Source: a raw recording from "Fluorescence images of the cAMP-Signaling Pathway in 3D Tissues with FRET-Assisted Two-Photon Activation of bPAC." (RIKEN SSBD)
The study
BPAC, a light-activated enzyme that makes cAMP, is fused to mTFP1, meant to absorb two-photon light and pass the energy to bPAC by FRET. The tool, 2pabPAC, is tested in MDCK cysts and mouse liver; controls lack it or carry its Y72L mutant.

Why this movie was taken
It is one of several cyst trials, compared with cysts without 2pabPAC. A live 3D cyst of MDCK dog kidney cells carries 2pabPAC and the PKA sensor Booster-PKA. Left: sensor brightness (grey). Right: smoothed acceptor/donor ratio over the baseline median, shaded by brightness, from blue (0.80) through cyan, green and yellow to red (1.35 or more); higher means more PKA activity. Channel identity is inferred. Each frame averages 5 central planes 2 µm apart; 0.166 µm/pixel. Frames are 20 s apart within runs: 5 baseline (0-80 s), 20 after local two-photon stimulation of 3 cells (152-532 s), 10 after whole-field one-photon light (585-765 s). One black frame marks each pause, when light was presumably given. Target positions, doses and exact times are unknown, as is the meaning of "2nd" in the file name; the cyst may have been used before. Motion and bleaching are uncorrected, so the ratio may drift.

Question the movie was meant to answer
Does PKA activity change after local or whole-field light and, if so, in which cells, when and for how long?

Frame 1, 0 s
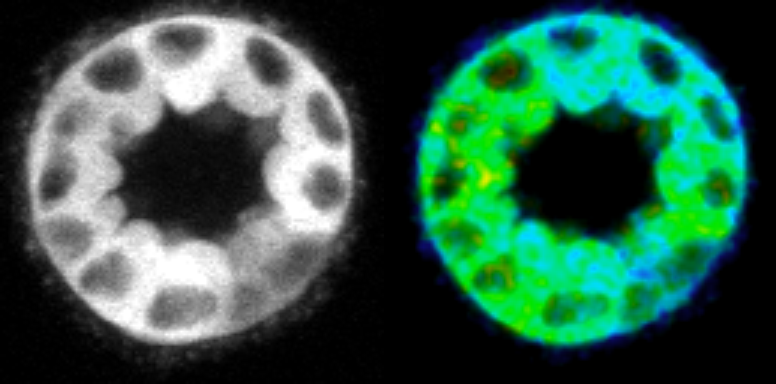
This is a hollow MDCK cyst: a single layer of about a dozen kidney epithelial cells enclosing a fluid-filled lumen. The cells' apical domes bulge into the lumen, while their basal sides form a smooth outer contour against the surroundings. Booster-PKA fills the cytoplasm and is largely excluded from the nuclei, which sit toward the basal side. Its brightness differs between neighbours, probably because they express different amounts.

PKA normally stays restrained by its regulatory subunits until cAMP binds them and frees the catalytic subunits. Phosphodiesterases then degrade cAMP and phosphatases reverse PKA's work, including on the sensor. In renal cysts generally, this pathway promotes chloride and fluid secretion into the lumen (PMC3594167). Here 2pabPAC should make cAMP on demand, so the experiment asks whether exciting three cells activates PKA only there, or whether cAMP or another signal reaches their neighbours, and how the whole cyst answers later.

The cyst is now at baseline. Most cytoplasm lies near the reference ratio, with no strongly activated cell. One flank reads almost 0.1 higher than the cells beyond it, and a single bright cell across the lumen stands about 0.04 above its neighbours. Uneven resting PKA activity could explain this, perhaps from cyclase activity in the dark: bPAC raised resting Booster-PKA signal in neurons without light (PMC8522238). Leftover activation or optical differences are also possible. Ratios over the sensor-poor nuclei are unreliable.

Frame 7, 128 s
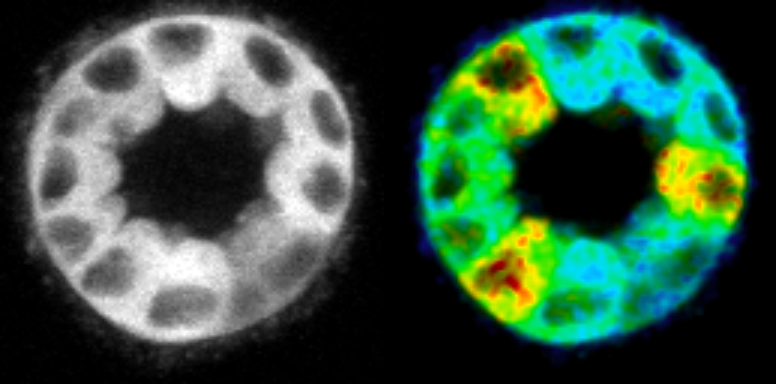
Three separated cells have switched on PKA, while the cells between them have not. This is the first view after the local two-photon pulse, and the match in number suggests these are the targets. 2pabPAC probably made cAMP in each, freeing PKA's catalytic subunits to phosphorylate Booster-PKA within the pause. The ratio is up by 0.16-0.18 from the basal side to the apical dome of each cell, as expected if cAMP or active PKA spreads quickly through the cytoplasm.

At one clear border the rise drops from nearly full to nothing within about 3 µm, and no unstimulated cell rises by more than about 0.015, so little effective cAMP has crossed so far. Weak gap-junction coupling could explain this, since dye injected into resting MDCK monolayers stains only about two cells on average (PMC8198183); so could phosphodiesterase activity. Nor is there the broad spread of PKA activation that prostaglandin E2 causes in confluent MDCK cells (PMC10945702).

Cell shape barely changes, but the targets dim by about 6% relative to the other cells. Donor passing more energy to acceptor would do this, and so would light-induced donor bleaching; reversal would argue for signalling.

The higher flank held level through baseline, so no leftover activity was visibly fading there. The isolated target is the cell that already stood slightly above its neighbours at rest, so that margin should not be counted as response.

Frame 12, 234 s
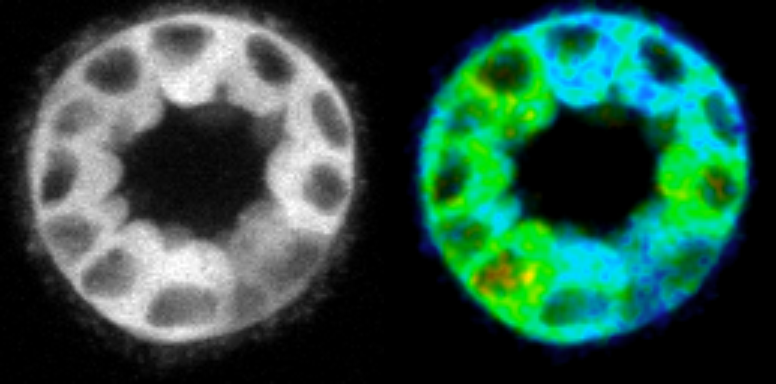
The three activated cells are switching PKA signalling back off in parallel. Over 100 s each loses roughly two-thirds of its rise, on average from about 0.17 to 0.06 above rest, in a fairly steady fall that is gentlest in the first 20 s. In neurons, the cAMP-gated current evoked by a brief bPAC flash halves in about 10 s (PMC8522238), so cAMP synthesis has probably stopped and cAMP itself may have dropped well before the sensor. Phosphodiesterases would clear the cAMP, regulatory subunits recapture PKA's catalytic subunits, and phosphatases strip phosphate from Booster-PKA; the sensor shows only the end of this chain.

This reversal supports real signalling, since permanent donor bleaching would not recover. The targets' dimming relative to other cells also halves, from about 6% to 3%, as expected if the donor is getting its fluorescence back. Shutdown is incomplete in all three: the two that seem to blend into the flank keep at least as much of their rise as the isolated one, and only look closer to rest because their neighbours read higher.

No wave reaches the cells between targets. The flank cells between the two targets there do not rise; they slip by about 0.02, much like unstimulated cells elsewhere, so no cAMP leakage is detectable. Cell shape and lumen size hardly change, so this brief pulse causes no visible swelling.

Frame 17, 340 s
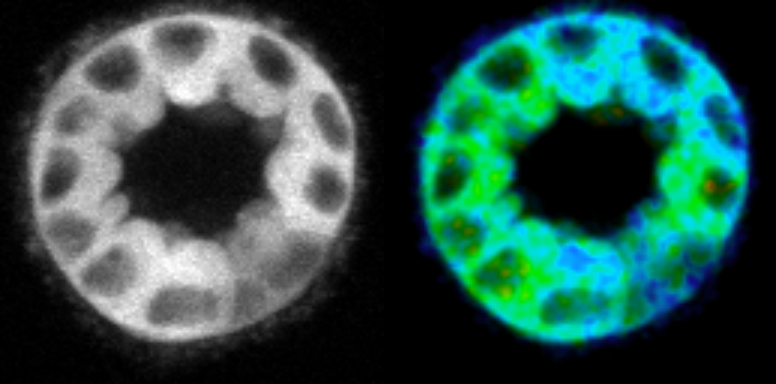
The three stimulated cells finish returning to their own resting PKA level. At the start of these 100 s they still hold about a third of their initial rise; by the end the excess over unstimulated cells is 0.01 or less, no larger than frame-to-frame flicker. The isolated target still stands a little above its neighbours, but by about the margin it had before the pulse, so this is its resting position rather than residual activation.

The ratio falls more slowly now because there is less left to lose. One exponential decay with a time constant near two minutes describes each target since the pulse, so no separate slow phase of residual cAMP or delayed dephosphorylation is needed. Which step sets that pace, cAMP breakdown, recapture of catalytic subunits or sensor dephosphorylation, cannot be told from the ratio. For comparison, PKA activity in neurons took about 10 min to settle after a brief flash to a membrane-anchored relative of bPAC (PMC8522238).

The targets' brightness deficit against other cells has also disappeared, so little lasting donor damage is apparent. The isolated target's neighbours do not rise as it declines, so its signal appears to be extinguished within the cell rather than passed on in amounts that activate PKA next door. Unstimulated cells stay level or drift marginally down. Cell shape and lumen remain steady.

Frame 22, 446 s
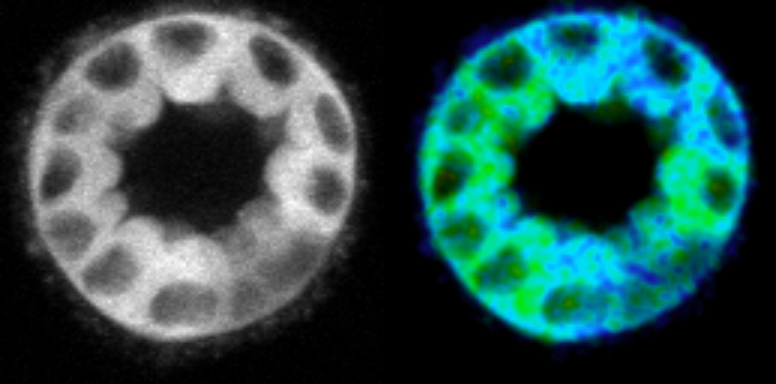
The cyst is at rest: PKA signalling in the three stimulated cells does not change detectably over these 100 s apart from a slight drift shared with the whole epithelium. Relative to unstimulated cells, each target stays within about 0.02 of its level before the pulse. The isolated target remains slightly above its neighbours, as it did at baseline, and the other two lie within a flank that was already high.

The pulse therefore left no measurable residue: 2pabPAC has presumably fallen dark, and phosphodiesterases and phosphatases have returned PKA signalling to each cell's earlier balance. That the cells return to different levels argues for stable differences between them, in resting PKA activity or in optics, and against lasting donor bleaching by the pulse.

The ratio drifts down by about 0.02 across the layer, slightly more in the flank just before this interval than elsewhere. Cysts lacking 2pabPAC drift down at least as much over the whole recording, so bleaching probably accounts for most of it, rather than falling PKA activity.

The neighbours of the isolated target show no delayed rise, so PKA activation remains confined even at this late stage. Cell shape and lumen size are steady, with no visible secretory swelling.

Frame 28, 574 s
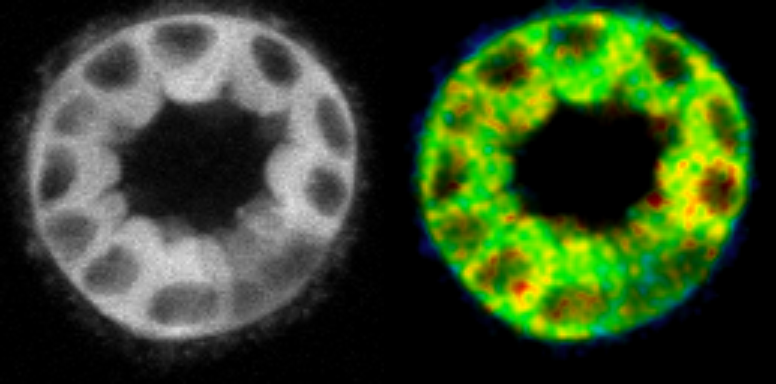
Every cell that can be resolved in the cyst has now switched PKA on. The three targets and their neighbours stay at rest through the last frame before the pause, then the ratio is 0.14-0.24 higher all around the epithelium in the first frame after it. Whole-field light presumably drove 2pabPAC throughout the layer, raising cAMP in all cells together; no wave from a source cell is visible, though the pause could hide one.

The neighbours that stayed quiet after the local pulse now respond, so their earlier silence was not due to a faulty sensor or missing PKA. This strengthens the case for confined local activation. The three targets rise by about 0.2 again, little more than after the local pulse, so that pulse had pushed single cells nearly as far as whole-field light does. The isolated target simply keeps roughly its resting margin.

The dimmest cells rise as much as the bright ones, so response size does not follow sensor brightness. The higher flank rises least, and its lead over the other cells almost vanishes. That would fit cells that started partly active approaching a ceiling of the sensor or of PKA, though stronger cAMP breakdown there is possible.

Sensor brightness drops by about 9%. In cysts lacking 2pabPAC it falls only about 1% across the same pause and the ratio moves by about 0.01, so the drop here probably reflects donor losing energy to acceptor more than bleaching. Cell shape and lumen are unchanged.

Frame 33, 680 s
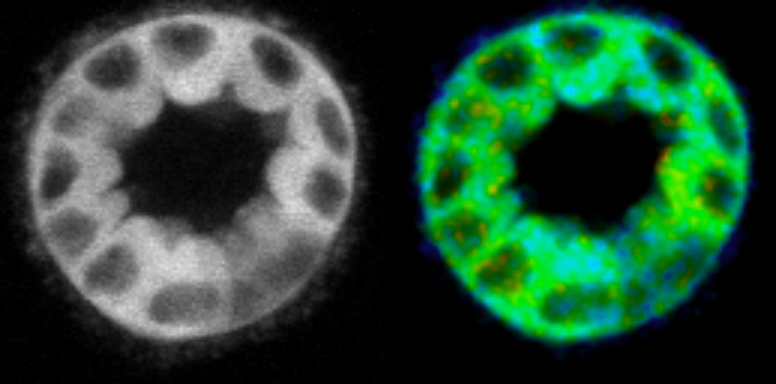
The whole epithelium is now switching PKA back off. Activity holds near its peak for about 20 s, has dipped by roughly a tenth after 40 s and about a third after 60 s, and stands at about half its rise by the end of these 100 s, still declining. The short plateau suggests that cAMP stayed high enough to keep PKA busy until bPAC shut off, or that the sensor was near saturation. After that, phosphodiesterases and phosphatases probably dominate.

Cells all around the ring decline together, so each probably clears its own cAMP; no front of recovery crosses the layer. This reversal means that permanent donor bleaching cannot explain most of the whole-field rise. Sensor brightness also stops its earlier steady decline, as expected if the donor regains fluorescence while slow bleaching continues.

Recovery is fairly even once each cell's own resting level is considered. The isolated target and the higher flank still read above other cells, but each has lost about half of its rise, like the rest, so neither clearly lags; they are heading back toward levels that were higher before the light. The local pulse therefore left no sign of slower PKA shutdown in the isolated target. The lumen does not visibly swell.

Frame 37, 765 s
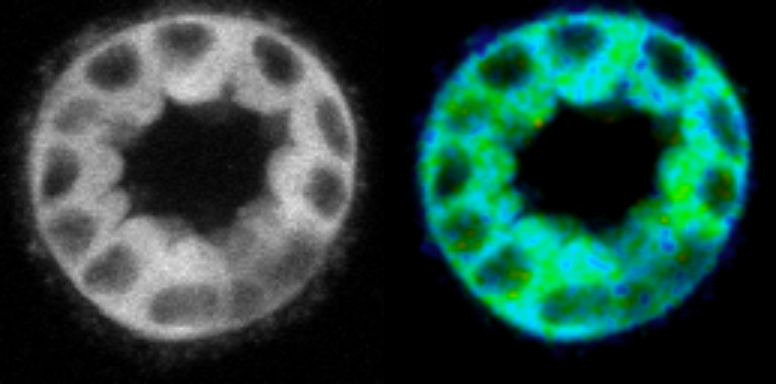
The cyst is completing its recovery: PKA activity falls in nearly every cell, faster in the first 40 s of this interval and more gently afterwards. Most unstimulated cytoplasm ends near or slightly below the reference ratio. With cAMP synthesis presumably over, phosphodiesterases and phosphatases have undone about four-fifths of the whole-field response within three minutes; outside the flank the ratio is still roughly 0.04 above its level just before the light, so PKA signalling may not be fully at rest. Slow drift makes the exact resting level uncertain.

The higher flank falls essentially back to its level before the light, narrowing its gap with the other cells. The isolated target declines in step with unstimulated cells and ends above its neighbours by about the margin it had at baseline. Since that margin preceded both light treatments, it calls for a stable feature of this cell, such as a slightly higher resting PKA activity or an optical bias, rather than donor bleaching by the local pulse.

Taken together, the local pulse activated PKA transiently in three cells, without detectable spread, and whole-field light activated all resolved cells transiently. Lumen and cell shape stay steady, so neither response drove visible swelling. Two cysts lacking 2pabPAC, taken through the same sequence on another day, show no comparable rise after either light, which supports 2pabPAC as the cause.

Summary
In this MDCK cyst, a single epithelial layer surrounds a lumen, and Booster-PKA reports the balance between PKA and opposing phosphatases. 2pabPAC should make cAMP in light, which frees PKA's catalytic subunits. Phosphodiesterases and phosphatases then restore rest.

At baseline (0-80 s), PKA signal was uneven but steady, with one flank about 0.09 higher and the later isolated target about 0.03 above its neighbours. After the local pulse, three separated cells were 0.16-0.18 higher in the first frame (152 s in the recording's own timing), with sharp borders. They fell fairly steadily, with a time constant near two minutes: about a third of the rise remained at 252 s and none was measurable from about 352 s. After whole-field light, every resolved cell was 0.14-0.24 higher at 585 s, dim cells as much as bright ones. That response held for about 20 s, had lost a third by 645 s and about four-fifths by 765 s.

Cells therefore appear to switch PKA on and off largely individually. Beneath a gradual bleaching-like decline, sensor brightness dipped in the targets by about 6% and recovered with the ratio, as donor losing energy to acceptor would. Cell shape and lumen stayed steady.

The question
Yes: PKA activity rose after both kinds of light. The local response occupied three cells, presumably the targets, at 152 s, and was over about 200 s later, with no detectable spread. The whole-field response involved all resolved cells at 585 s and had mostly, but not entirely, reversed by 765 s.

The movie answers where and how long clearly, but onset only partly, because the pauses hide it. Target identity is inferred, and drift blurs the endpoint. Reversal argues against permanent bleaching as the main cause. Two cysts lacking 2pabPAC showed no comparable rise after either light, only downward drift and a step of about 0.01 after whole-field light, so 2pabPAC is the likely cause; they were recorded on another day.

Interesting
1. PKA activation stopped at cell borders, within about 3 µm at one of them, although the neighbours later responded to whole-field light. Resting MDCK cells pass injected dye poorly (PMC8198183), so weak junctional cAMP transfer is plausible, as is strong phosphodiesterase activity. The prostaglandin E2 relay known in confluent MDCK cells (PMC10945702) was not seen. Confinement is fairly certain at this sensitivity; its mechanism is not. Test it with a direct cAMP sensor, phosphodiesterase inhibition and gap-junction blockade.

2. Cells had different resting levels. The isolated target returned to its own, so its late margin is not residue or damage from the pulse, whereas the flank's lead nearly vanished at the whole-field peak. A sensor or PKA ceiling acting on partly active cells would explain that convergence; dark cyclase activity, known for bPAC in neurons (PMC8522238), could supply the resting signal, but optical bias remains open. Test it with PKA inhibition, a phosphorylation-dead sensor and a maximal cAMP stimulus.

3. Whole-field activity held for about 20 s, whereas the local response had already lost about a tenth by then and a quarter by 40 s. A larger cAMP load, sensor saturation or simply different delays between light and first frame could explain this modest difference. My confidence in any cause is low because doses and pulse times are unknown. Test it with dose series and recorded light times, imaging cAMP and PKA together.

